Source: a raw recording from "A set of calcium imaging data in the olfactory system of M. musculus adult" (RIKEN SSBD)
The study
In vivo two-photon GCaMP imaging of olfactory sensory neurons, their axon terminals in bulb glomeruli, and mitral/tufted cells, comparing activity during nasal airflow and during odors at several dilutions.

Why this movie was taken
It is one trial of a concentration series that also includes a blank and other odor mixtures. It shows GCaMP3 (brighter when calcium rises) in mitral/tufted cells, inferred to be dendrites in glomeruli, in a living tracheotomized mouse. The odor is a mixture containing acetophenone, 1:300 (inferred from a file label; proportions unknown). Artificial sniffing, one cycle per 0.6 s (inferred). Stimulus times are not recorded; odor onset near 55 s is only inferred from sampled trials of the series. Both panels show the same 509 x 24 µm strip, 0.66 µm per pixel. Top: fluorescence, lightly smoothed. Bottom: dF/F against the mean of 48-53 s, blurred by 4 µm: black no change, red +30%, yellow +80%, white +150% or more, blue -25%, cyan -50%. 207 frames, 0.106 s apart, each the mean of 3 scans, cover 48.0-69.8 s of a 73 s recording. No motion or bleaching correction.

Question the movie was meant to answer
Does fluorescence change during the trial, and if so where along the strip, when, in which direction and with what relation to the sniff cycle?

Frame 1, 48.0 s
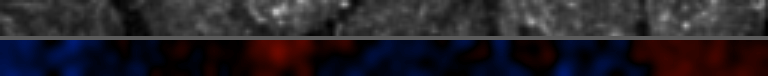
The strip crosses the glomerular layer of the olfactory bulb, where the dendritic tufts of mitral and tufted cells probably supply the GCaMP3 signal. Roughly five tuft-filled territories, likely glomeruli, lie side by side, parted by dark gaps that could be unlabelled periglomerular cell bodies or small vessels. The second may hold two glomeruli, since its bright puncta fill only one part, behind a curved rim. In the mouse, each glomerulus collects axons from sensory neurons expressing one odorant receptor. Their glutamate, amplified by external tufted cells and shared among sister dendrites, raises calcium through NMDA receptors and voltage-gated channels, while periglomerular and short-axon cells restrain it. Airflow alone can drive this pathway, since sensory neurons also respond to air pressure (PMC8007577), so artificial sniffing should pace activity before any odor arrives. The experiment asks how the acetophenone mixture changes that activity: which glomeruli it excites or suppresses, and whether they stay locked to the sniff.

For now the dendrites are in their pre-odor state. Calcium is about 5% above its baseline mean among the bright puncta and in the last territory on the right, and about 5% below it in the first on the left. Glomeruli may therefore sit at different phases of ongoing activity, but one frame cannot separate sniff-locked from spontaneous fluctuation, or from noise or slight tissue movement.

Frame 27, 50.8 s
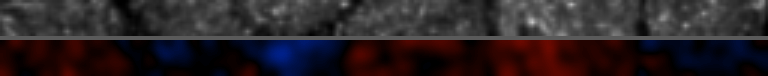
The glomeruli are cycling around their baseline before the odor, with a period close to 0.6 s that fits the inferred sniff. Dendrites among the bright puncta rise to about +5% at 48.0 and 49.8 s, three cycles apart, and fall to between -4 and -7% at about 48.3, 49.0 and 50.8 s, all some 0.35 s into the cycle. The first territory does nearly the opposite, and by 50.8 s it, the middle and the fourth are 4-7% up while the punctate one is low. The last keeps time with the punctate one. This strengthens the sniff-locked reading left open earlier. Next to the bright puncta, the other part of their territory hardly swings at all, about 1%, which supports two glomeruli there, only one of them sensitive to airflow.

Airflow through the nose probably drives sensory-neuron input each cycle. Different phases could reflect differences in receptor sensitivity and in inhibition by periglomerular cells; elsewhere, mitral and tufted cells are known to fire at different sniff phases. Averaged over a territory the changes stay within about 10%, and GCaMP3's slow kinetics probably blunt them. Movement is an unlikely main cause: the tissue shifts sideways by under 0.1 µm, and a quiet glomerulus lies between two that cycle, though movement in depth cannot be measured here.

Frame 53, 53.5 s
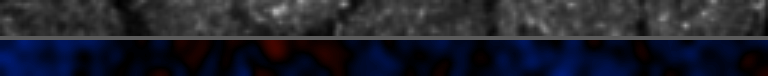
The glomeruli keep alternating around baseline with no sustained rise, so the odor does not appear to have reached the dendrites yet. Folding the times by 0.6 s keeps the pattern consistent: the fourth territory is high at 50.8, 52.5 and 53.1 s, in one part of the cycle, and low at 51.2, 51.7 and 53.5 s, in another. The first and middle territories peak just before it, by less than 0.1 s. The punctate territory runs against them, low at 50.8, 52.5 and 53.1 s but about 6% up at 52.1 s. By 53.5 s the first, middle and fourth have dropped below the mean while the punctate one is slightly up again.

This supports at least two phase groups, probably from airflow-driven input arriving earlier or later, or being cut off by feedforward inhibition. Absolute phase is unknown because sniff times were not recorded. Each glomerulus holds its own phase from cycle to cycle, and the one left of the bright puncta still barely swings, so the rhythm belongs to particular glomeruli rather than to the tissue as a whole.

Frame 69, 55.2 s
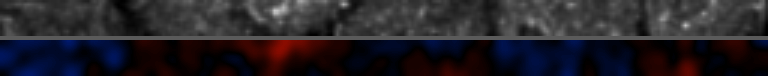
The glomeruli are still being paced by the rhythm, about once per inferred 0.6 s sniff, with no sustained odor response as the inferred onset time arrives. Dendrites in the first, middle and fourth territories are near or above baseline at 53.8, 54.3 and 54.9 s, when the punctate territory is below it. At 54.0, 54.7 and 55.2 s the punctate territory is raised by 5-6% and the first and fourth are low; the middle one is low or near baseline. The last territory dips with the punctate one and has done so in every earlier cycle, so it belongs to the same phase group, although its mean has sunk by a few percent and its peaks now barely reach baseline.

The punctate and last glomeruli are high at 55.2 s at their usual phase and within the earlier range, so this need not signal odor. Alternating airflow-driven excitation and periglomerular inhibition remains plausible. The tissue shifts sideways by less than 0.1 µm with the rhythm, which would change a territory's brightness by 2% at most, so breathing-like movement can supply little of the antiphase pattern unless it acts mainly in depth.

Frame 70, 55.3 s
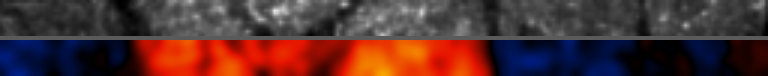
The odor has probably reached the nose: mitral and tufted dendrites in neighbouring glomeruli are strongly excited together. Within about 0.1 s, calcium climbs to about 33% above baseline left of the bright puncta, 23% among the puncta and 43% in the middle territory, well beyond their earlier cycling of 10% or less. Existing puncta brighten in place and the rise stops abruptly at the gap before the fourth territory, which argues against tissue movement and fits separate receptor inputs. The area left of the puncta hardly responded to airflow and now outdoes them, as expected if it is a glomerulus with its own receptor. Sensory axons probably released a synchronous burst of glutamate, amplified by external tufted cells and shared among sister dendrites.

The punctate and middle glomeruli alternated during airflow alone, and 0.6 s earlier, at 54.7 s, the middle one was at baseline. The odor therefore seems to override their airflow phases. The first and fourth stay about 5% low, as they were at 54.7 s, so lateral inhibition need not be invoked. The last remains near baseline. Whether the rise persists or follows each sniff is still open.

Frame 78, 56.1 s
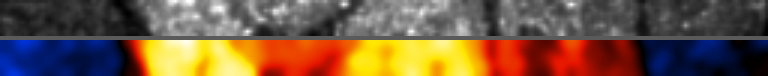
The odor input is now recruiting the glomeruli separately. The glomerulus left of the bright puncta, the leftmost excited one, climbs to about 130% by 55.6 s, eases to 70% at 55.9 s and is back at 100% by 56.1 s, so it is driven sniff by sniff. The one with bright puncta peaks at 40-50% at 55.5 and 56.0 s with a dip near 20% at 55.7 s. It keeps the sniff period but peaks 0.2-0.3 s later in the cycle than under airflow alone, so odor now sets its timing. The middle glomerulus peaks near 135% at 55.7 s and has already fallen to 85% by 56.1 s without a second peak, as if its drive were failing after one sniff. In the series' blank trial the leftmost excited and middle glomeruli rise by only 20-35% at this time, so most of their response is to odor.

The fourth skips its expected rise near 55.5 s and sinks to -12%, then reaches about 20% by 56.1 s, near its usual phase. Its receptors may be less sensitive, or early inhibition may have delayed it. The first falls to -11% and loses its rhythm, even at its expected high phases. Lateral inhibition could do this, but in other work suppressed mitral and tufted calcium nearly always came with reduced glutamate input (PMC8059884), so lost airflow drive is at least as likely.

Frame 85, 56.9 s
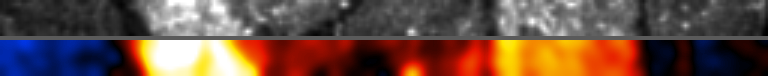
Odor excitation is shifting between glomeruli rather than rising everywhere. Dendrites in the leftmost excited glomerulus climb from about 100% to 140% at 56.7 s and hold there, probably because repeated glutamate input outpaces calcium clearance and GCaMP3 decay. The fourth steps up to about 33% at 56.3 s, dips to 23% at 56.5 s and reaches 55% by 56.8-56.9 s, so sniffs seem to add there. The glomerulus with bright puncta peaks again near 45% at 56.6 s, about one inferred sniff after 56.0 s, still sniff-paced.

The middle glomerulus falls smoothly from about 85% to 15% without a new sniff peak. Its drive probably ended, through lost sensory input, periglomerular inhibition or presynaptic suppression of sensory axons, leaving calcium to clear. One punctum stays near 50-60% and the edge facing the fourth near 30%, perhaps processes of differently driven cells.

The first glomerulus remains about 11% below baseline with no swing at any point of the cycle, which fits sustained inhibition or lost airflow drive. The last dips to -8% at 56.4 s and recovers towards baseline.

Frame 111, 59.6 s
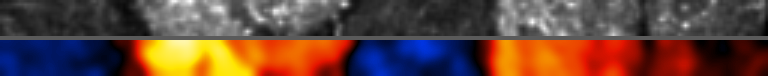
The odor response is settling into a sniff-paced pattern, and the middle glomerulus has switched from excitation to suppression. Its dendrites cross baseline at about 57.5 s and keep sliding, to -8% at 58.2 s and 12-14% down from 59 s, without a visible sniff peak. Simple calcium clearance cannot explain the undershoot; lost glutamate input, periglomerular inhibition or presynaptic silencing of sensory axons probably removed even its airflow-driven calcium. The bright punctum there decays more slowly, gone by about 58.4 s. The first glomerulus also remains suppressed, near -10%, and has lost its rhythm. Since both stay flat beside neighbours that swing by 30%, the swings are neural rather than tissue movement.

The glomerulus with bright puncta swings between about 15% and 40%, high at 57.2, 57.8 and 59.6 s. The fourth is lower at 57.8 and 59.6 s but peaks near 70% at 58.1, 58.7 and 59.2 s, when the punctate one is low. They still alternate, yet both peak later in the cycle than under airflow alone, by about 0.25 s and 0.1 s, so the odor has reset their timing and not just overridden it briefly.

The leftmost excited glomerulus declines from sniff peaks of about 135% to 110%, while its troughs deepen to 84%, perhaps through receptor adaptation or growing inhibition. The last builds sniff peaks from about 6% to 15%, above its pre-odor swing, so it is weakly excited too.

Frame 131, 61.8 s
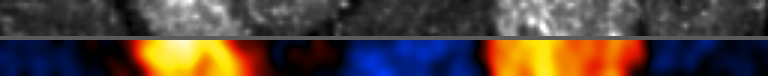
The odor drive begins to fail in several glomeruli almost together. Until about 61 s the response is steady: dendrites in the punctate glomerulus peak at 40-44% with every sniff, and the last glomerulus peaks at 14-18%. Then the last skips its next peak and sinks to -4% at 61.4-61.6 s, the punctate one peaks at only 34% at 61.3 s and drops to 2% by 61.8 s, well below its earlier troughs of 13-19%, and the first rises from about -9% to -2%. A change reaching so many glomeruli within half a second suggests that the odor is being withdrawn, rather than receptors adapting one by one. The series' blank trial gives the middle glomerulus a new brief rise from 61.5 s, about 6 s after its first, as if the air supply switched then.

The fourth glomerulus keeps its drive, swinging between about 35% and 72%. The leftmost excited one declines, with sniff peaks of 106, 99, 93 and 83% and troughs of 64-72%. Its peaks precede those of the punctate glomerulus by about 0.2 s, and the fourth follows after another 0.25 s, so three sniff phases fit separate receptor inputs.

The middle glomerulus holds near -14% without a sniff peak, so its suppression is controlled separately from that of the first.

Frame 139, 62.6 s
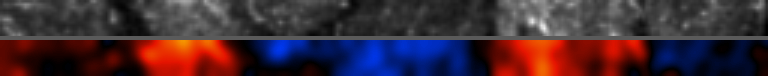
The leftmost excited and punctate glomeruli lose odor drive, probably because the odor is ending, though its offset time was not recorded. Dendrites in the leftmost excited glomerulus drop from about 83% at 61.8 s to 38% at 62.2 s, and their next sniff peak, at 62.4 s, reaches only 45%, half the previous one; by 62.6 s they are at 30%. Their sniff peaks had been falling by only 6-10 points each. The punctate glomerulus goes from baseline to -12% at 62.3 s, lifts to -4% at 62.5 s and slips again, so a weak sniff response survives below baseline. It is at -6% at 62.6 s, a phase when it was near +30% at 61.4 s. Falling glutamate release, with lingering inhibition, could explain that undershoot.

The fourth still peaks with the sniff at 62.3 s, near 50%, before falling to 23%. It also lagged at onset, so its input may decay later, or the others may simply be inhibited.

The first rises slightly above baseline at 62.1 and 62.6 s, suggesting release from suppression. It now peaks about 0.2 s before the fourth, where the two had nearly coincided before odor. The middle one stays at -14% and gives no rise like the 20% seen in the blank trial at this time, so it seems truly unresponsive.

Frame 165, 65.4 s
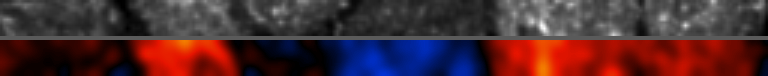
The mitral and tufted dendrites are returning toward baseline by different routes. In the fourth glomerulus the odor drive is weakening but still paced by sniffs: at one phase of the 0.6 s cycle, calcium goes from about 39% at 63.0 and 63.6 s to 27% at 65.4 s, with a trough near 14% at 64.4 s. The leftmost excited glomerulus eases more gently, its sniff peaks going from about 38% to 27%. Both outlast GCaMP3's usual decay, so residual odor or lingering network excitation probably still feeds them.

The last glomerulus does the reverse: its equal-phase calcium rises from near zero at 63.0 s to about 17% at 65.4 s, probably a late rebound as inhibition lifts. The first, freed from suppression, swings between baseline and about 17%, a wider range than before the odor. The punctate one climbs from about -10% to baseline, and its peaks have drifted back to within 0.1 s of their pre-odor phase. It now rises with the fourth because the fourth peaks about 0.17 s later than before odor, so it is the fourth whose timing stays altered. The middle remains at -13 to -15% with almost no sniff peaks, so its inhibition or lost input outlasts the others'.

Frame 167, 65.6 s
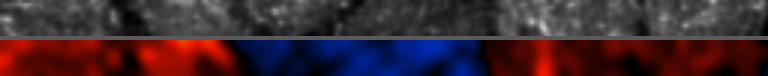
The glomeruli are moving through one sniff phase on top of their slow recovery. Within 0.2 s, dendritic calcium falls from about 27% to 10% above baseline in the fourth glomerulus and from 17% to 9% in the last, while the punctate one slips from baseline to about -6%. The first does the opposite, rising from 4% to 14%, mostly after 65.5 s. The fourth's low matches its trough at 64.4 s, two inferred cycles earlier, so this is rhythm rather than sudden loss of odor drive.

Glutamate release has probably paused in the falling glomeruli while airflow input reaches the first. The fall is quick for GCaMP3, but the middle glomerulus, between the punctate and the fourth, moves by only about 2%, and the tissue shifts sideways by less than 0.1 µm, so tissue tilt is unlikely to create the opposition. The leftmost excited glomerulus falls as well, from about 27% to 19%, so its slow decline carries a sniff rhythm. Only the middle, near -11 to -13%, is nearly unmoved.

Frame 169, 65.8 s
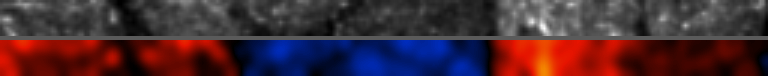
The fourth glomerulus receives its next excitatory burst, so residual drive there is still arriving sniff by sniff. Its dendrites stay near 12% above baseline at 65.7 s, then jump to 28% by 65.8 s, 0.2 s after the trough and at the phase of the 62.3 s peak, six inferred cycles earlier. Sensory axons probably release glutamate together, with external tufted cells amplifying it. One narrow band reaches about 47%, perhaps a more strongly driven dendrite, although it borders a dark gap where slight movement would also alter brightness.

Existing puncta brighten in place, and the rise stops sharply at the silent middle glomerulus. The first has just peaked at 20% and turns down to 16%. The punctate glomerulus remains at -9% and the last is only starting up, at 8%, so both lag the fourth by about a frame and may receive later input. The leftmost excited one is in its trough, near 13%.

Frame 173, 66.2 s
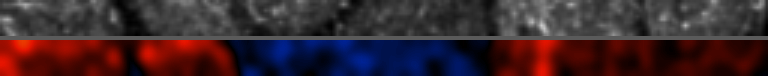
The glomeruli complete one inferred sniff cycle, and the burst in the fourth fades before the next. Its dendrites peak near 35% at 65.9 s, then fall through 27% and 17% to 11% by 66.2 s, matching the low 0.6 s earlier. The narrow band peaks near 56% and keeps about 25%, so it stays above its surroundings.

The punctate glomerulus rises from about -9% to baseline at 65.9-66.0 s and sinks again, while the last goes from 8% to 14% and back to 6%. Both follow the fourth within about 0.1 s.

The first does the reverse, dropping to 4% at 66.0 s and regaining 15% by 66.2 s. Later airflow input or feedforward inhibition could explain this. The fourth's decline spreads over 0.3 s, a pace that fits calcium clearance after glutamate release stops. The leftmost excited glomerulus follows the sniff too, from 13% to 21% at 66.0 s and back to 14%. The suppressed middle one lifts from -13% to -7% as the others fall, a small change against its flat course before.

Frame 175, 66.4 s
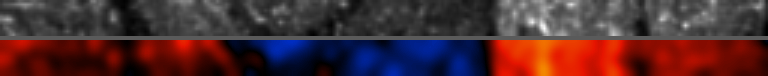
The fourth glomerulus receives another sniff-timed burst as strong as the last, so its residual drive is not fading measurably from one cycle to the next. Its dendrites rise from about 11% to 23% at 66.3 s and 34% at 66.4 s, matching the upstroke at 65.8 s, one inferred cycle earlier. The narrow band again leads in strength, reaching about 50%. Renewed glutamate release from its sensory axons, amplified by external tufted cells, probably adds calcium before the previous load has cleared.

The last glomerulus holds near 6% until 66.3 s, then reaches 17%, while the punctate one stays between -6 and -9%. This repeats their lag behind the fourth and fits later or weaker input. The first slips from about 17% to 10%, again out of step with the fourth. Existing puncta in the fourth brighten in place, as expected for calcium rather than movement. The middle glomerulus sinks back to about -10%, without a burst of its own.

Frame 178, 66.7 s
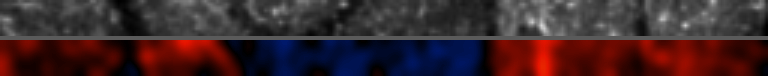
The glomeruli finish another inferred sniff, and the burst in the fourth clears before new input arrives. Its dendrites fall from about 33-34% at 66.4-66.5 s to 24% at 66.6 s and 15% at 66.7 s. As in the last cycle, the decline takes about 0.3 s, which fits calcium clearance after glutamate release stops. The narrow band still holds about 29%, again suggesting stronger drive there.

The last glomerulus peaks near 23% at 66.5 s and the punctate one reaches baseline at 66.5-66.6 s before both sink, repeating their roughly 0.1 s lag. The first bottoms near 3% at 66.6 s, 0.6 s after its previous low, and regains 7% as the others fall. The leftmost excited glomerulus peaks with the punctate one, near 18%, and drops to 12%. The middle one lifts from -12% to -6% in step with the first, as it did one sniff earlier, which hints at a weak airflow rhythm returning beneath its suppression.

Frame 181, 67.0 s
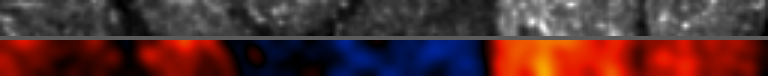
The fourth glomerulus takes in a third sniff-timed burst with no loss of strength, so its drive long after the main response has settled rather than steadily fading. Its dendrites wait near 14% until 66.8 s, then reach about 26% at 66.9 s and 38% at 67.0 s, one inferred cycle after the 66.4 s upstroke; the narrow band reaches about 56%. Residual odor or heightened excitability of external tufted cells could keep airflow-driven glutamate release this effective.

The last glomerulus rises to about 22% and the punctate one from -7% to -2% only at 67.0 s, repeating their lag. The first peaks near 18% at 66.9 s, then falls to 11% as the others climb, 0.6 s after its previous peak.

The leftmost excited glomerulus dips to about 9% and regains 17%, continuing its own sniff rhythm. The middle rises to -3% at 66.8 s and sinks to -8% while the fourth climbs, so its weak modulation runs with the first, as it did before odor.

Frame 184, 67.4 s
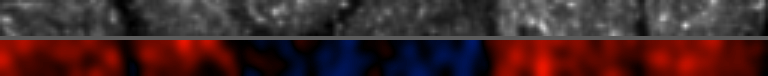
The burst in the fourth glomerulus clears on schedule, so its dendrites are still being driven and released once per inferred sniff. Their calcium falls evenly from about 38% at 67.0 s through 31% and 23% to 15% at 67.4 s, repeating the 0.3 s decline of the last cycle. That pace fits calcium clearance and GCaMP3 decay once glutamate release stops. The narrow band drops from about 56% to 25%, keeping more calcium than its neighbours.

The last glomerulus peaks near 26% at 67.1 s, keeping its lag of about 0.1 s. The punctate one peaks with it at 5%, now above baseline rather than only reaching it, so its suppression may be easing. The first dips to 5% at 67.1-67.2 s, 0.6 s after its previous low, then regains 12%.

The middle glomerulus lies near -10% and lifts to -3% at 67.4 s. It made similar lifts near 66.2 and 66.8 s, which supports weak sniff-timed modulation beneath its inhibition. The leftmost excited one peaks near 20% at 67.1 s and falls to 12%.

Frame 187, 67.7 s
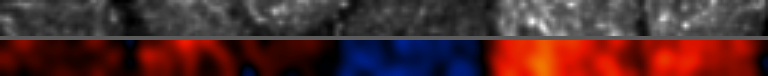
The fourth glomerulus receives a fourth sniff-timed burst, little diminished. Its dendrites leave their trough near 15% at 67.4-67.5 s and reach about 24% at 67.6 s and 32% at 67.7 s, against 34-38% in the previous three peaks; the narrow band reaches about 48%. Renewed glutamate release, boosted by external tufted cells, remains the likely cause.

The last glomerulus bottoms near 10% at 67.5 s and rises to 24%, while the punctate one goes from about -5% to +4%. Their lag persists, and the punctate peak is again above baseline, supporting fading suppression.

The first peaks near 17% at 67.5 s and drops to 7% by 67.7 s, half a cycle out of step with the rising glomeruli, as in the previous cycles. Airflow input that arrives earlier and is cut off while theirs begins could explain it.

The middle glomerulus slips from about -3% to -8% as the fourth rises, supporting weak sniff modulation in step with the first. The leftmost excited one goes from about 9% to 13%, on its way to its own sniff peak.

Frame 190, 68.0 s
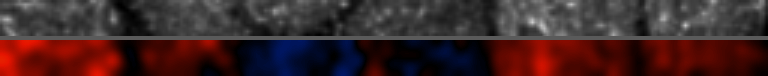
The fourth glomerulus clears its burst while the first takes its turn, completing another inferred sniff. Calcium in the fourth falls from about 32% at 67.7 s to 25%, 15% and 13% at 68.0 s, and the narrow band from about 48% to 23%, again at a pace that fits clearance after glutamate release stops. The last holds near 24% until 67.8 s, then follows to 10%.

The first bottoms near 3% at 67.8 s, 0.6 s or so after its previous low, and reaches 18% by 68.0 s, matching its recent peaks while still rising. The punctate glomerulus falls over the same time from about 4% to -5%, and the leftmost excited one from 16% to 8%. Airflow input to the first and inhibition or a pause in the others could act together here. Sideways movement of the tissue is too small to produce swings of this size.

The middle glomerulus lifts from -9% to baseline together with the first, its fourth lift one sniff apart and the first to reach baseline, so its airflow rhythm is returning as suppression eases.

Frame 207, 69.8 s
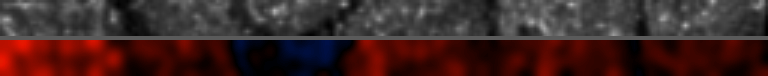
The middle glomerulus is coming out of suppression, and its dendrites again swing with the inferred sniff. At one phase of the 0.6 s cycle, their calcium climbs from baseline at 68.0 s to 6-7% above it at 68.6 and 69.3 s and 10% at 69.8 s. At the opposite phase it is still below baseline, by about 7% at 68.3 s, 5% at 68.9 s and 4% at 69.6 s. The swing has regained its pre-odor size, about 5% either way, and its pre-odor phase. Lost glutamate input, or presynaptic or periglomerular inhibition, is probably recovering, letting airflow drive back in.

The fourth glomerulus still reaches about 22-25% at 68.3 and 69.5 s, but its troughs deepen to roughly 7%. The leftmost excited one swings between about 3% and 14%, so the slow odor component is nearly gone.

The first and middle now alternate with the punctate, fourth and last glomeruli. The punctate one is again close to its pre-odor phase, whereas the fourth peaks about 0.17 s later than before odor, so its phase has not returned. The first ends with larger swings and a higher mean than before odor, about 12% up, perhaps a rebound.

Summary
Each glomerulus gathers sensory axons that express one odorant receptor onto shared mitral and tufted dendrites, whose calcium reflects glutamate input set against periglomerular inhibition. From 48 to 55.2 s, territories cycled within about 10% of baseline, once per 0.6 s and in at least two phases, probably driven by airflow; the leftmost excited glomerulus hardly cycled. At 55.3 s it, the punctate and the middle glomeruli rose together within about 0.1 s, and the leftmost excited one reached 130% at 55.6 s and 140% at 56.7 s. The fourth joined from 56.1 s and later peaked near 70%. The middle reached about 135%, fell below baseline by 57.5 s and stayed 10-15% down for most of ten seconds, while the first was about 10% down until 61.4 s; both lost their sniff rhythm. Between 61.3 and 62.2 s the last, punctate and leftmost excited glomeruli all dropped and the first was released, probably at odor offset. The fourth kept receiving sniff-timed bursts of 32-38%, and the middle rose above baseline again only from 68.6 s. Percentages are territory averages and probably underestimates, because the detector offset was not subtracted.

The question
The movie largely answers it. Fluorescence clearly changes, differently by territory. Three neighbouring glomeruli rise at 55.3 s and the fourth 0.8 s later; the first falls, and the middle reverses from excitation to suppression. The last gains small sniff peaks of up to 18% by 61 s, dips, then rises to nearly 30% at 68.3 s. Cycling near 0.6 s appears before, during and after the response. It is not simply tissue movement: sideways shifts stay below 0.1 µm, and the rhythm disappears from the first and middle glomeruli while their neighbours swing by 30%. Odor delays the punctate peaks by about 0.25 s and the fourth's by 0.1-0.2 s; only the punctate one later returns close to its old phase. Absolute phase is unknown because sniff times were not recorded, and movement in depth cannot be measured. The blank trial of the series shows the same resting rhythm, but only brief rises of up to about 35% in the middle and leftmost excited glomeruli near 55.5 s, again in the middle near 61.5-62 s, and no sustained suppression. Those brief rises suggest that switching the air supply, or trace odor, contributes a little; most of the response is odor. The 1:900 trial repeats the sequence with the same timing, except that the last glomerulus rises only after 62 s.

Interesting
First, the middle glomerulus switches from about +135% to a -15% undershoot after little more than one sniff, and loses even its airflow rhythm. It does so again at 1:900 and 1:8100. Delayed periglomerular or presynaptic inhibition could do this, but in other work suppressed mitral and tufted calcium nearly always accompanied reduced glutamate input (PMC8059884), which points to the sensory axons. I am confident of the switch, not the mechanism. Imaging its sensory axons alongside the dendrites, with GABA-B and GABA-A blockers, would separate the sites.

Second, the fourth glomerulus receives nearly undiminished bursts from 65.8 to 67.7 s, after its neighbours have faded, and peaks about 0.17 s later in the sniff than before odor, while the first and middle are close to their old phases. Residual odor or a lasting change in its excitability could explain this. I am fairly sure of the delay. Recorded sniffs, an odor sensor and longer trials would test the cause.

Third, a narrow band within the fourth is consistently brighter after the odor, near 50-55% when its surroundings reach 35%, though it hardly stood out before. It may be one strongly driven dendrite, or an edge effect beside the dark gap. I am unsure; sparse labelling and volumetric imaging could decide.

